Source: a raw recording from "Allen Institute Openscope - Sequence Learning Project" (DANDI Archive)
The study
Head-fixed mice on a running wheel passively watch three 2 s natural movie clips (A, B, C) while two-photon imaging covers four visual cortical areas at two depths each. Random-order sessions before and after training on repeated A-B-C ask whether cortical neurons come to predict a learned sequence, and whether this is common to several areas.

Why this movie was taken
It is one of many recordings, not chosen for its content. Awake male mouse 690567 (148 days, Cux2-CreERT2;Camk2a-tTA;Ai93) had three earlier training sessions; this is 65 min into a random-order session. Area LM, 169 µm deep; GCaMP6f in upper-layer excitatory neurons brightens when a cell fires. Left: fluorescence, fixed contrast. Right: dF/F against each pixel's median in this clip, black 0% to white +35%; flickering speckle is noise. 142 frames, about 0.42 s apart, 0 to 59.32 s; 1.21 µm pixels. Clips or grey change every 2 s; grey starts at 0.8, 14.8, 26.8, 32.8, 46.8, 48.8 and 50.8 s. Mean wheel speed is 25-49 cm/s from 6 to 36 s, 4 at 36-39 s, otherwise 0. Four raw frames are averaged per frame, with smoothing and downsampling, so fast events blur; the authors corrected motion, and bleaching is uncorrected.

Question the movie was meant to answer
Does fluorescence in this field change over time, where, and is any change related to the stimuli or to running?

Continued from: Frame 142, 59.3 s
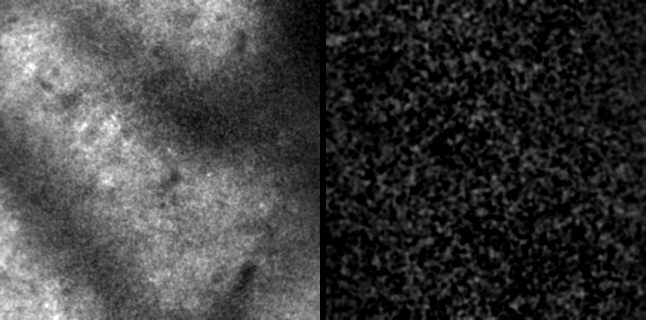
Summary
LM's upper-layer excitatory neurons load calcium when they spike. GCaMP6f therefore reports short bouts as bright somata or processes, against neuropil pooled from many fine processes. Firing here is sparse, and most flares fade within about a second. While the mouse runs (6-36 s), different small groups fire at set moments of each clip. A structure at the top flares within a second of clip C's onset (11.4, 17.2, 19.4, 25.2, 31.6 s). A set including the lower-right soma fires as C ends (6.7, 12.6, 26.5, 32.8 s). Clip B drives a lower-left cell (23.1, 29.4, 35.3 s), then central cells (24.4, 30.3, 36.2 s). Clip A's cells repeat less regularly (9.3, 13.5 s). Once the mouse slows, clips pass almost unanswered (37-50 s), apart from isolated weaker sites (37.4, 38.7, 40.0 s). Strong firing then returns in grey (50.9, 51.7 s) and during clips (54.7, 56.0 s), in other cells. Neuropil rises and falls by several per cent across the field, with the tissue structure staying in place.

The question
Largely answered. Fluorescence changes in scattered single cells and in neuropil across the field. During running the cell changes are related to the stimuli: activity patterns at the same moment of the same clip resemble each other far more than those in different clips (mean correlation 0.23 against 0.01; p about 0.0002 when clip labels are shuffled). The top structure fired after all five C onsets during running, and the lower-left cell after all three of B. After slowing there was no such match (0.01 against 0.01): no response by these cells to three Cs or four Bs. Sites more than 20% up numbered about 1.5 per frame in running, 0.1 from 37 to 51 s and 0.4 afterwards. Running alone is not sufficient (near-silent at 16.4, 22.7 and 34.1 s), nor necessary for firing (51.7, 56.0 s). Another LM recording of this mouse, still throughout, also shows clip-matched firing, so a state that accompanied running here, rather than running itself, may matter. One running bout prevents firm attribution, and too few learned A-B-C steps occur to test prediction.

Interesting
1. Clips are represented by brief episodes in successive cells: in B, the lower-left cell at about 0.3-0.6 s, a cell by the central gap at 1.0-1.2 s, then a central cell at 1.4-1.6 s. V1 shows similarly sparse, precisely timed episodes (PMC8397750). Confidence is high for the timing. Test: compare these episodes after A-B-C steps and other steps across the session; a learned prediction should shift or scale them.

2. Neuropil and somata change separately: neuropil fell as cells rose (13.5, 24.4 s) and lifted with no cell standing out (59.3 s). During running it also followed clip and moment (label shuffle, p about 0.0003), highest in B. Coherent neuropil driven by shared input is known in V1 (PMC5519560); light level or blood volume could add to it. Depth shifts look unlikely, since fine structure never changes. Test: co-image a calcium-insensitive red marker.

3. Clip-matched firing stopped as the mouse slowed, and when bursts returned at rest they came from cells not tied to clips. Loss of arousal could do this, since locomotion makes responses across mouse visual areas more reliable (PMC8967903). Confidence is moderate for the change, low for its cause, from one episode. Test: relate pupil size, eye position and face movement to response reliability across many running stops.

